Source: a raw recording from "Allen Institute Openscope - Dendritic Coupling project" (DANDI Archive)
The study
Awake head-fixed mice, free to run on a wheel, watch Gabor-patch sequences and natural movies to which they were habituated and whose patterns are violated in later sessions. Two depths of a visual cortical area are imaged at once to ask whether coupling between apical dendrites and cell bodies depends on how well visual input matches predictions.

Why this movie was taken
It is one of many recordings, not chosen for what it shows, and may be uneventful. Male mouse 644972 (Rbp4-Cre;Camk2a-tTA;Ai93, 155 days), posteromedial visual area, two-photon GCaMP6f in layer 5 pyramidal neurons; brightening reports calcium rises. Left: nominal 18 µm, aimed at apical dendrites. Right: nominal 297 µm, aimed at cell bodies. A bright cell can ghost at the same spot in the other panel (crosstalk). Forward movies: 'flower' 0.7-9.7 s; 'worms' 10.7-19.7, 20.7-29.7 and 30.7-39.8 s; 'Touch of Evil' 40.8-49.8 s; blank screen between. Running speed 0-2 cm/s. Excerpt of 50.11 s, 160 frames, each averaging 3 raw frames (9.5 Hz); motion-corrected and denoised by the authors; fixed contrast per panel. Scale not recorded; orientation may be rotated or mirrored.

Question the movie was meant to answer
Which dendritic and somatic structures change brightness during familiar forward movies, when, and do the two planes change together?

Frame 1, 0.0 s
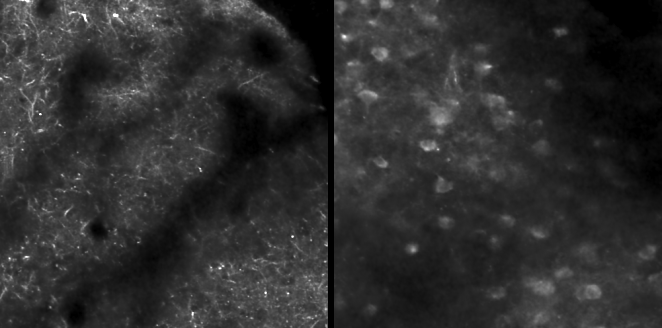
Layer 5 pyramidal neurons join deep and superficial cortex: the cell body fires the spikes, while its apical dendrite climbs to layer 1, where tuft branches collect input that, from other work, includes feedback from higher areas and thalamus. Back-propagating spikes can carry calcium up into the tuft, and strong tuft input can trigger dendritic calcium spikes that promote bursts at the soma, yet single branches can also act locally. The experiment asks how tightly the two compartments are coupled when a trained mouse sees movies it expects. GCaMP6f reports calcium entry, rising within about a hundred milliseconds and fading over several hundred, so each frame here (about 0.3 s) blurs single spikes.

At this moment the screen is blank and the mouse is almost still. The superficial plane holds a mesh of fine branches and bright puncta, probably tuft segments cut along or across their length, possibly with some axons; blood vessels interrupt it as dark bands and holes. In the deep plane, somata appear as rings because GCaMP is largely kept out of the nucleus, and one tapers into a dendrite-like process. A few cells are brighter, but a single frame cannot separate activity from high indicator expression or resting calcium. No tuft branch can be traced to its soma.

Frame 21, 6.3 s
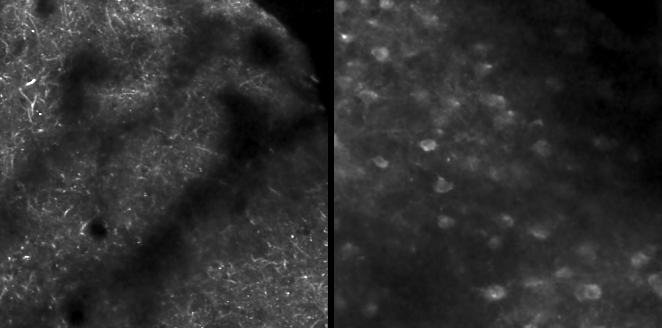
Small groups of layer 5 neurons are taking turns being active, and superficial branches already rise with some of them. Two deep-plane cells bright during the blank, a compact soma and a diffuse one beneath dendrite-like processes, dimmed by about 2 s, so at 0.0 s their brightness was at least partly a calcium transient. After the flower movie began, two mid-field somata rose together at 2.2 s and peaked at 2.5 s, just as a long straight branch, a shorter mid-field segment and several short segments did the same. This joint rise, mostly over by 3.2 s, is compatible with spikes invading tufts or with shared input; the branches do not overlie the active somata, so crosstalk does not explain it. At 4.1-4.4 s another soma brightened with curved and straight segments, then others toward the lower corner near 5.4 and 6.3 s.

Three well-separated groups of puncta, bright together at 0.0 s, were bright together again from 5.4 to 6.3 s, overlapping the lower-corner somata. They may belong to one neuron's tuft or axon, or share input. Several ring-shaped somata stayed steady, probably reflecting indicator level and resting calcium. A single movie pass cannot show visual tuning.

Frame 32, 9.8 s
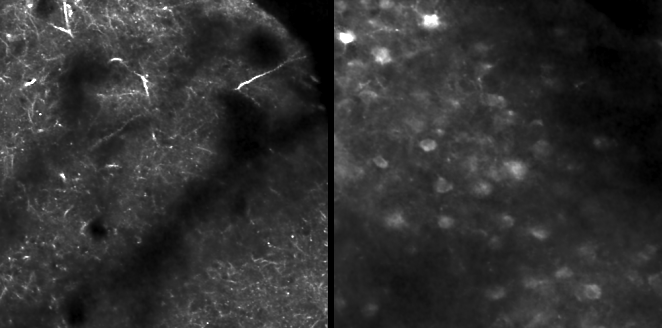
Calcium rises in both compartments again, more widely than at 2.5 s. Two somata near the deep plane's upper corner become very bright, a neighbour brightens moderately and several blurred, probably out-of-focus cells light up. In the superficial plane a forked branch at the top appears, together with the same long straight branch and mid-field segment seen at 2.5 s; one of the two mid-field somata active then rises with them again. That repeat makes a stable link between this cell and these branches more likely, through spike invasion of its own tuft or through a shared input. The bright branches do not overlie these somata, although one corner soma leaves a faint ghost at its own spot.

Most of the rise is present by 9.5 s and one corner soma is already raised at 9.1 s, before the flower movie ends at 9.7 s, so an offset response is an unlikely cause. An arousal change could still recruit several cells together.

Earlier, the lower-corner somata dimmed by 6.9 s. Three others rose at 7.6 s and had mostly faded by 8.2 s, and one rose at 9.1 s, with only small superficial changes, so deep activity did not always have a visible tuft counterpart.

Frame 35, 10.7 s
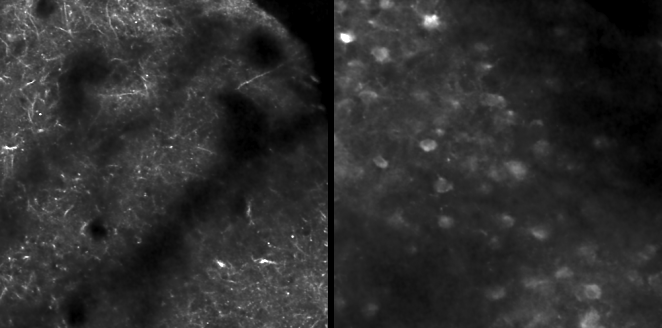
The joint rise at 9.8 s is subsiding, faster in most tuft branches than in the brightest cell bodies. In the superficial plane, the forked and curved segments fade to near background by 10.7 s and the long straight branch dims steadily. In the deep plane, the out-of-focus cells and the moderately active neighbour also fade, but the two brightest somata stay bright. Thin dendrites generally clear calcium faster because of their high surface-to-volume ratio; continued somatic firing could also explain the difference, and display clipping may hide some somatic decline.

Another coincidence appears at 10.7 s in different structures: three superficial segments across the vessel brighten along with a soma at the deep plane's lower edge, all inconspicuous at 10.4 s. Their positions differ between panels, so crosstalk is unlikely, but shared input remains as plausible as coupling within one neuron. The 'worms' movie begins around this moment, too close to the frame's averaging window to call this a visual response.

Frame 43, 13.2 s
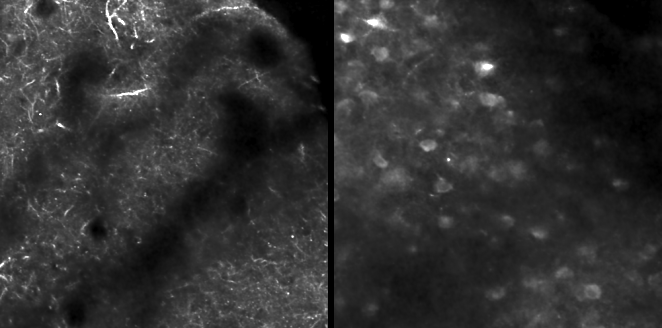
Individual layer 5 neurons fire strongly in two waves during the 'worms' movie, and tuft branches light up with each. The three superficial segments and lower-edge soma from 10.7 s persist at 11.0 s and have faded by 11.7 s.

In the first wave, by 11.7 s, one soma becomes very bright along with thin dendrites leaving it, probably a spike burst carrying calcium into proximal dendrites. A top branch and a short mid-field fork brighten with it; beside the fork lies a fainter blur at the soma's own position, its ghost, while the sharp fork itself is separate. The long straight branch also brightens, for the third time with the same diffuse mid-field soma, after 2.5 and 9.8 s. The bursting soma is still bright at 12.0 s and mostly faded by 12.9 s.

In the second wave, two other somata begin rising faintly at 12.9 s and are bright by 13.2 s, one corner soma rises again, and a different branched dendrite at the top and a straight mid-field segment follow the same course. The mouse moved slightly in this period (mean 1 cm/s from 12.5 to 15 s), so arousal may recruit several cells at once. Repeated co-timing supports linked compartments, but shared input would also produce it, and a single pass cannot establish visual drive.

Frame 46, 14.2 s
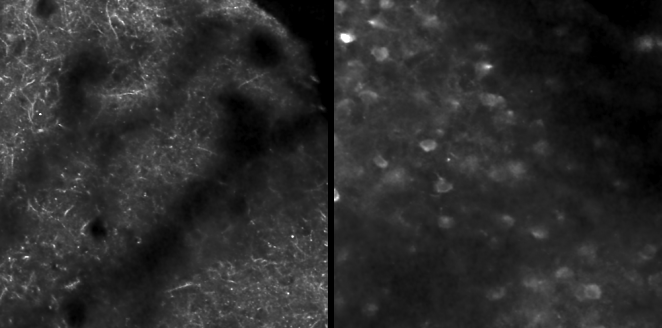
The second wave is subsiding, and calcium again lasts longer in one cell body than in the tuft branches. In the superficial plane, the branched dendrite at the top and the straight mid-field segment stay bright to 13.6 s, dim together at 13.9 s and are near background by 14.2 s. A diffuse, probably out-of-focus deep cell rises and falls over nearly the same frames, peaking at 13.6 s, so it is a candidate partner for these branches, though one shared event cannot show it. Two sharper somata also fade, while the one nearest the upper corner stays very bright. That could mean continued spiking or slow clearance from a larger volume, and clipping may hide its decline.

A smaller coincidence starts at 14.2 s: a soma at the deep plane's side edge, faint at 13.9 s, brightens along with a straight segment and a cluster of short processes on opposite sides of the large vessel. Their positions do not match across planes, so crosstalk is unlikely, but one frame of shared onset cannot separate coupling from common input or chance.

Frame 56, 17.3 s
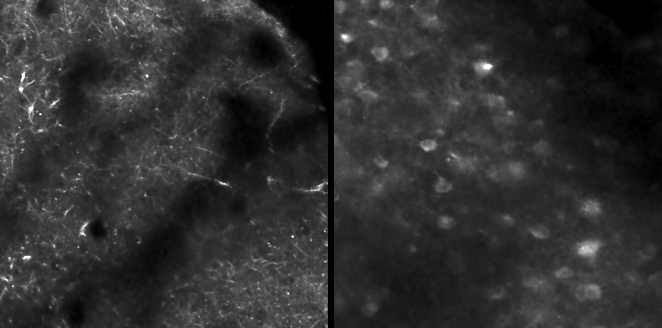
Layer 5 calcium activity falls quiet for about two seconds while the 'worms' movie keeps playing, then rises in both compartments together from 17.0 s. The side-edge soma from 14.2 s, the straight segment and the cluster of short processes have nearly faded by 14.8 s. The upper-corner soma declines over about 2 s, reaching half its peak only near 15.3 s and its usual bright resting level by about 16 s; this is slow for GCaMP6f after one burst, so it probably kept spiking for a while.

At 17.0 s a short deep dendrite, which had flickered at 14.8 s, is brightest, and two diffuse somata toward the lower corner begin to rise, peaking at 17.3 s as a compact soma higher up joins. Thick superficial processes, a segment beside the large vessel, a curved branch and an edge segment follow; all were inconspicuous at 16.7 s. The vessel and edge segments share the two diffuse somata's time course almost exactly. The thick side-edge processes were among the branches lit at 2.5 s, and a faint diffuse deep soma accompanies them both times. No branch overlies a bright soma. A few bursting neurons whose spikes invade their tufts would fit, as would shared input; within one frame, soma and tuft begin together.

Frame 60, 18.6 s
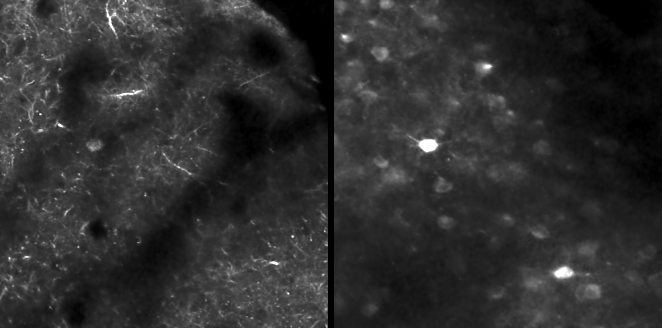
Two layer 5 neurons begin strong calcium rises in quick succession as the 17.3 s event clears. Its superficial branches dim first, mostly by 18.0 s, while the largest diffuse soma near the lower corner fades more gradually.

A ring-shaped soma brightens slightly at 18.0 s, strongly at 18.3 s, and by 18.6 s is bright throughout, with thin dendrites visible, probably from a burst of spikes. A lower soma rises slightly at 18.3 s and strongly at 18.6 s, with a thin process beside it.

The top fork and a nearly straight branch rise faintly at 18.3 s and strongly at 18.6 s. The nearly straight branch, and a short segment across the vessel, follow the lower soma frame by frame. The top fork and the straight mid-field segment, which rose with a diffuse deep cell at 13.2-13.6 s, rise with that same cell again, so this combination has now recurred. The ring-shaped soma leads all the branches by about one frame, which is compatible with back-propagating spikes but leaves it without an obvious branch of its own. The new superficial ring exactly matches that soma's position and timing, so it is crosstalk; the bright branches do not match any of these somata in position.

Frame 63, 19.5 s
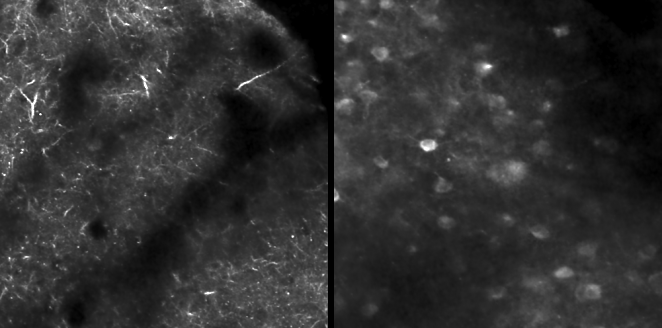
The two strongly active layer 5 neurons recover over this interval, then a different set of somata and tuft branches rises together at 19.5 s. The top fork and the segments near the vessel have largely faded by 19.2 s. The lower soma also dims substantially, while the upper one returns to a bright ring, its calcium clearing more slowly or being renewed by further spikes. Its superficial ghost fades with it, supporting crosstalk.

At 19.5 s, a large diffuse patch in the deep plane brightens, the mid-field cell that was active at 2.5, 9.8 and 11.7 s, and the long straight branch beside the vessel and its mid-field companion brighten with it for the fourth time. Such repeated co-timing is hard to put down to chance, although a shared input could still produce it. Several smaller somata, including two at the side edge and one near the upper edge, a fork near the edge of the superficial plane, a short branch and a segment near the bottom also light up. Nearly all were weak at 19.2 s, and the bright branches lack matching active somata. 'Worms' ends at about 19.7 s, within this frame's window, so an offset response is not established.

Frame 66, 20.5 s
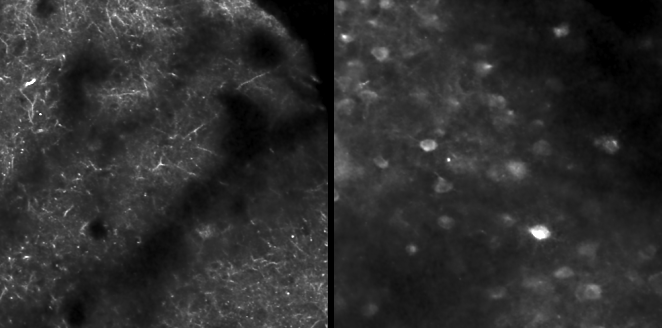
One layer 5 neuron goes through a strong calcium rise in the blank gap between 'worms' showings, while the 19.5 s event subsides. Its soma, faint at 19.5 s, is brighter at 19.9 s and saturated with thin processes around it at 20.2 s, probably from a spike burst. A star-shaped branch and a nearby straight segment in the superficial plane appear at 19.9 s, peak at 20.2 s and fade by 20.5 s, when the soma is still very bright. A sharp deep-plane punctum follows a similar course and could be an apical dendrite cut crosswise, possibly from a deeper cell. The soma's superficial ghost is a faint patch at its own position, well away from these branches, so crosstalk does not explain them.

The earlier fork, short branch and long straight branch stay bright at 19.9 s, then fade; the diffuse patch peaks at 19.9 s and declines. A short thick segment beside the fork outlasts them. Another soma brightens at 20.5 s without a clear tuft partner, so coupling remains variable or partly unseen.

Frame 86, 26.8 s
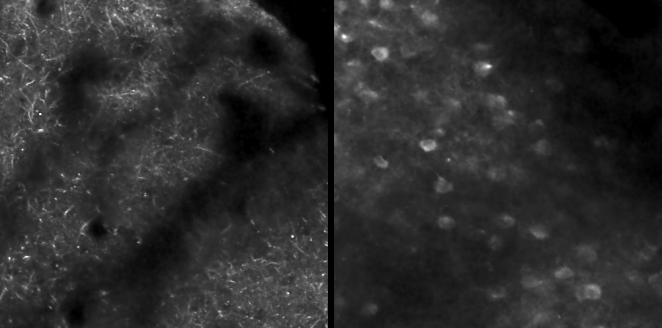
Layer 5 activity settles into a long lull as the second 'worms' showing begins, leaving mostly steady ring-shaped somata and a dim tuft mesh. The neuron that burst in the gap is a moderate ring by 21.4 s and near baseline by 22.7 s; the diffuse cell beside it and the thick superficial segment also fade. At 21.4 s an edge soma and a short edge segment in the superficial plane brighten together modestly, both back down by 22.7 s.

At 13.6 s, about 2.9 s into the first showing, several somata and branches were active; at the matching moment, 23.6 s, they are quiet. This weakens the idea that the movie reliably drove that wave, although adaptation or a changed internal state could also silence it.

The lull ends at 24.9-25.5 s. The thick side-edge processes seen at 2.5 and 17.3 s light up again, brightest at 25.2 s, with the same faint diffuse deep soma, while the compact soma higher up also brightens. A ring-shaped soma peaks slightly later, at 25.5 s, when the branches are already dimming, so it has no clear tuft partner of its own. The deep punctum brightens too while the earlier burst soma stays dim, so it more likely belongs to another cell. All are declining by 26.8 s.

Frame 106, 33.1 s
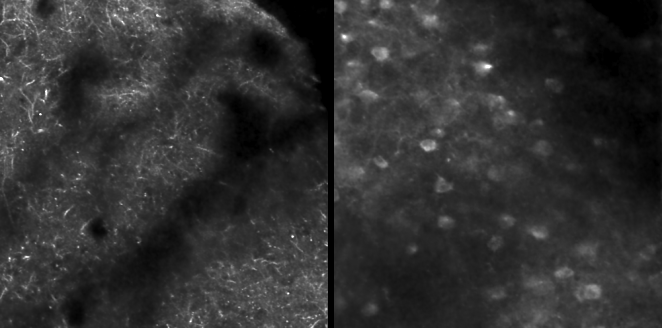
Layer 5 neurons leave the lull with several separate events late in the second 'worms' showing. At 27.7 s a side-edge soma and the compact soma higher up fill with calcium, probably from spike bursts, while clusters of branches at the top of the superficial plane brighten. The mid-top cluster also lit at 13.2 s, when the compact soma was active. The branches are dim by 28.4 s, but the compact soma takes nearly 2 s to halve, so it probably keeps spiking.

At 28.4-28.7 s the lower-corner soma that burst at 18.6 s bursts again, and the same nearly straight branch rises and falls with it. At 29.0-29.3 s a long, thick branch, a fork and a top branch brighten as blurred deep cells near the side edge rise; these largely fade by 29.9 s. The bright branches do not match the somata in position, so crosstalk does not explain them.

The compact soma brightens again at 30.9 s, but its mid-top cluster reaches only about a third of its 27.7 s level: invasion of the tuft may vary, or the link is loose. A small soma is bright from 30.6 s and an upper-edge soma rises sharply at 32.1 s, without clear tuft partners. At 33.1 s short superficial segments brighten with a diffuse side-edge cell. The third showing starts near 30.7 s, but one rise cannot establish an onset response.

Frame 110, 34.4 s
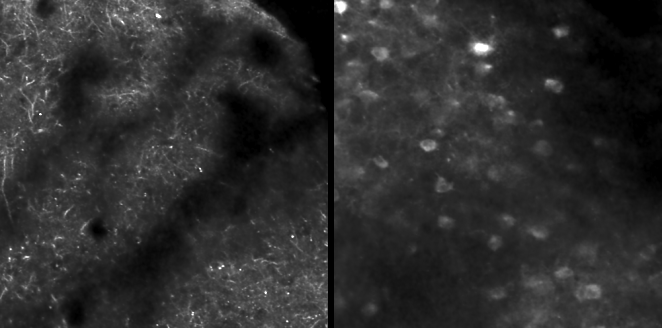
Several layer 5 neurons now become active in staggered order, and tuft branches light up in at least two steps. At 33.4 s a small soma near the middle of the lower half fills with calcium, the diffuse side-edge patch peaks, and a superficial fork and scattered segments brighten. The segments follow the side-edge patch most closely, falling by 33.7 s and weak by 34.0 s, while the small soma is still bright at 33.7 s. At 33.7 s the corner soma and another soma join as a long edge branch lights up; that branch is fading by 34.4 s with the second soma, while the corner soma stays bright.

A further soma climbs over about a second to saturation, with fine processes visible, which suggests sustained spiking. By 34.4 s the groups of superficial puncta seen at 0.0 and 5.7 s reappear faintly.

A faint glow also spreads over many deep processes at 33.4 s. The mouse moved slightly in this period (mean 1 cm/s from 32.5 to 35 s), as it did around the first showing's second wave, so arousal could have recruited cells both times. The activity falls at nearly the same movie time as that wave, but the neurons are largely different ones, and the second showing was quiet, so visual drive is poorly supported.

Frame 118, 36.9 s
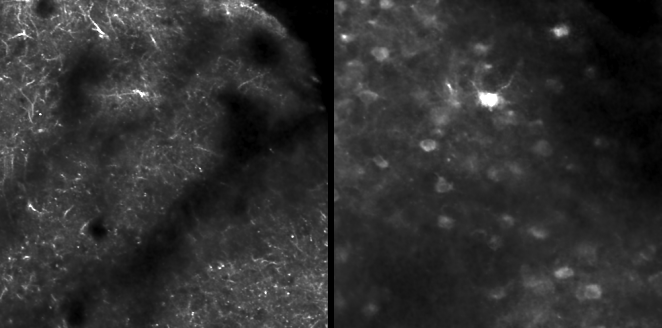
Two layer 5 neurons repeat earlier bursts, each with the superficial branches that accompanied it before. At 34.7-35.0 s the lower-corner soma brightens with the same thin, nearly straight branch and short segment across the vessel as at 18.6 and 28.7 s; both segments have faded by 35.3 s, while the soma dims more slowly. The sustained soma from 34.4 s declines over the same period.

At 36.2 s the diffuse cell and deep processes that were bright at 0.0 s rise again, with the same small top branches. By 36.6 s the soma that burst at 11.7 s brightens with its thin dendrites, and by 36.9 s it saturates, probably from continuing spikes. The same top branch and mid-field segment as at 11.7 s rise with it; a blur at the soma's own position is its ghost, but the sharp segment lies beside it. These repeats favour branches of the same neuron, or one stable shared input, over chance. A star-shaped superficial branch was already lit at 35.0 and 36.2 s, before this soma rose, so it probably belongs to another cell. A soma near the upper edge rises too.

This soma burst about 1 s into the first showing and about 6 s into this one, so neither burst is locked to a fixed movie moment.

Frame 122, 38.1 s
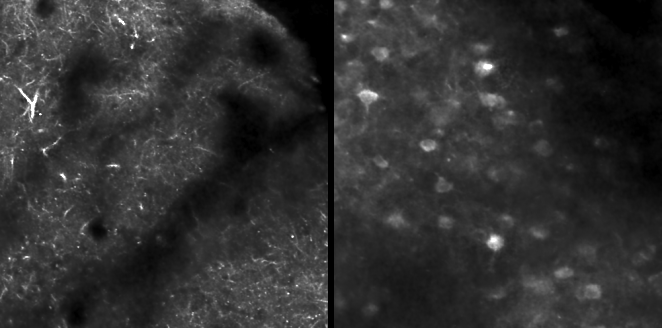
One layer 5 burst subsides, then several somata and tuft branches rise together. The large soma and its dendrites dim by 37.5 s, as does the soma near the upper edge. The mid-field superficial segment is weak by 37.2 s while that large soma is still very bright, so crosstalk alone is a poor explanation for it.

At 37.8 s a tapered soma near the side edge, a lower soma and the compact soma higher up begin to brighten. By 38.1 s all three are bright, a diffuse cell has joined, and a superficial fork and scattered short branches light up strongly. The mid-top branch cluster is among them, as at 13.2 and 27.7 s, when the same compact soma was also active. Slight somatic rises before the strong branch signals fit back-propagating spikes, though shared input remains possible.

The fork overlies the tapered soma's position, but it is sharply branched, and it was just as bright at 19.9 s while that soma stayed near baseline. It is therefore a real superficial branch rather than a somatic ghost, and it is not a consistent partner of this soma.

The compact soma has been active about 7 s into both the second and third showings, a hint of visual drive, but it also brightened at several other movie times.

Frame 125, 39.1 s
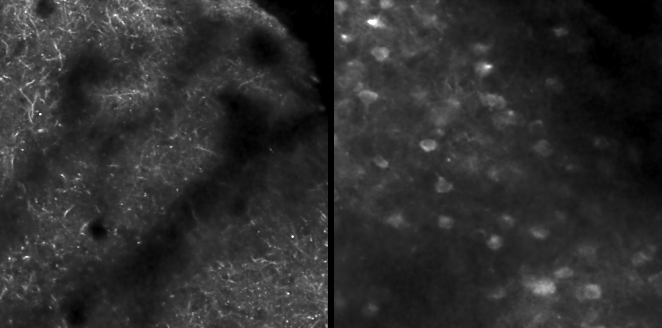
The shared rise at 38.1 s clears over about half a second, and two other layer 5 neurons then become active, at most weakly reflected in the superficial plane. The tapered soma starts dimming at 38.4 s while the superficial fork is still very bright. By 38.8 s the fork and most of the scattered short branches are near background. The lower soma stays bright to 38.4 s and is a modest ring by 39.1 s, while a small spot at the compact soma persists.

As these cells recover, a diffuse, probably out-of-focus cell toward the lower corner brightens at 38.4 s and is strongest around 38.8 s. Two slender superficial segments near the large vessel appear faintly at 38.4 s, peak with it at 38.8 s and are gone by 39.1 s, so it may have a weak tuft counterpart; a short curved segment elsewhere is lit at 38.8-39.1 s. A compact soma near the upper corner then rises abruptly at 39.1 s, with no branch following its course: its spikes may not have invaded the tuft strongly, or its branches may lie outside the imaged plane.

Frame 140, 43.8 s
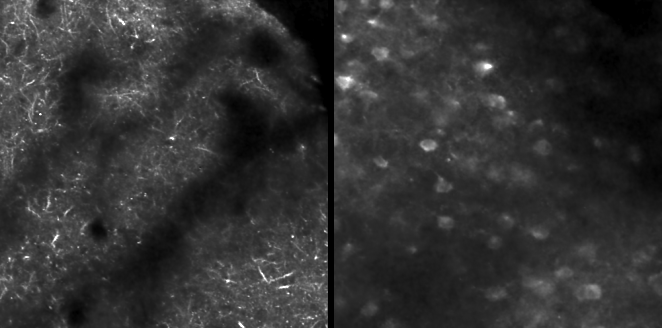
Layer 5 activity drops to a low level across the change to 'Touch of Evil', broken by two brief joint events, then rises in both compartments by 43.8 s. The compact corner soma from 39.1 s stays bright to 39.7 s and is fading by 40.7 s; another near the upper edge flashes at 39.7-40.0 s. Just after 'worms' ends, at 40.0-40.3 s, the diffuse cell that was bright at 0.0 and 36.2 s rises for the third time together with the same small top branches. No broad rise accompanies the movie's start near 40.8 s.

At 41.6 s the thick side-edge branches of 2.5, 17.3 and 25.2 s light up, again with their faint diffuse deep soma. The branches are dim by 42.2 s. A small compact soma brightens at the same time but stays bright through 42.9 s; it has often been active without these branches, so it is a weaker match.

By 43.8 s a side-edge soma and the compact soma higher up brighten strongly, with a V-shaped branch, short segments and the mid-top cluster, none matching them in position. The V-shaped branch starts with the side-edge soma at 43.5 s. The mid-top cluster joins the compact soma for the fourth time, after 13.2, 27.7 and 38.1 s; the side-edge soma of 27.7 s was a different cell. The recurring link is therefore to the compact soma, though shared input remains possible.

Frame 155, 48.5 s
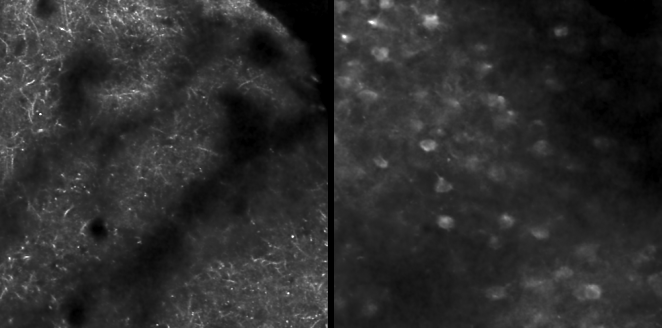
Layer 5 activity shifts from joint tuft and soma rises to mainly cell-body rises with weak tuft signal. By 44.8 s the V-shaped branch, short segments and top cluster are near background, while the compact soma and the side-edge soma are only partly dimmed, again fitting slower somatic clearance or further spikes.

A straight superficial branch beside the vessel is raised at 44.8 s and peaks at 45.1 s, with another side-edge soma on the same course; the branch is weak by 45.7 s and the soma dims later. A short deep dendrite also peaks at 45.1 s, but the neighbouring punctum only at 45.7 s, so the two probably belong to different cells. From 45.1 s a diffuse soma toward the lower corner rises, and the superficial groups of puncta seen at 5.4-6.3 s reappear with it, as they did then. Another lower soma follows at 46.0 s, also as before. The same sequence recurring about 40 s later suggests that these structures share a neuron or an input.

An upper soma then peaks at 46.6 s and four others rise between 47.0 and 47.9 s, dimming by 48.5 s. Superficial segments along the upper edge rise modestly at 47.6 s, when an upper-edge soma active with them at 19.9 s also rises; the rest of the tuft mesh stays quiet. The other cells' spikes may have invaded the tuft weakly, or their branches may lie outside the plane.

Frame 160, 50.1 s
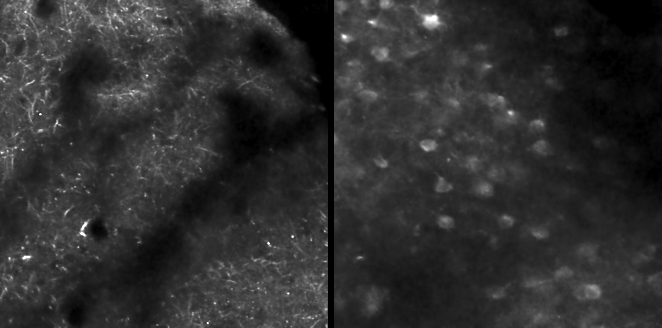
Layer 5 neurons keep activating one after another, with tuft calcium joining mainly at the end. A soma near the upper edge rises by 49.2 s and stays saturated to 50.1 s, probably from repeated spiking, with no clearly matching tuft event. A diffuse cell peaks at 49.2 s and fades; another diffuse mid-field cell rises at 49.5 s and is bright by 49.8 s, with faint superficial segments on the same course that also rose with it near 9.8 s. A crescent-shaped soma is still climbing at 50.1 s.

A small star-shaped superficial branch appears at 49.8 s. At 50.1 s a segment beside the small round vessel and a short one nearer the side edge brighten strongly, as a diffuse cell near the deep plane's lower edge rises. Spike invasion or shared input could explain this. A short deep process brightening then exactly matches the side-edge branch's position and timing, so it is probably crosstalk.

'Touch of Evil' ended near 49.8 s, but the rise had begun by 49.5 s. Rises around earlier movie ends also mostly began before the change, 29.7 s was followed by none and 39.8 s by only a small one, so a general offset response lacks support.

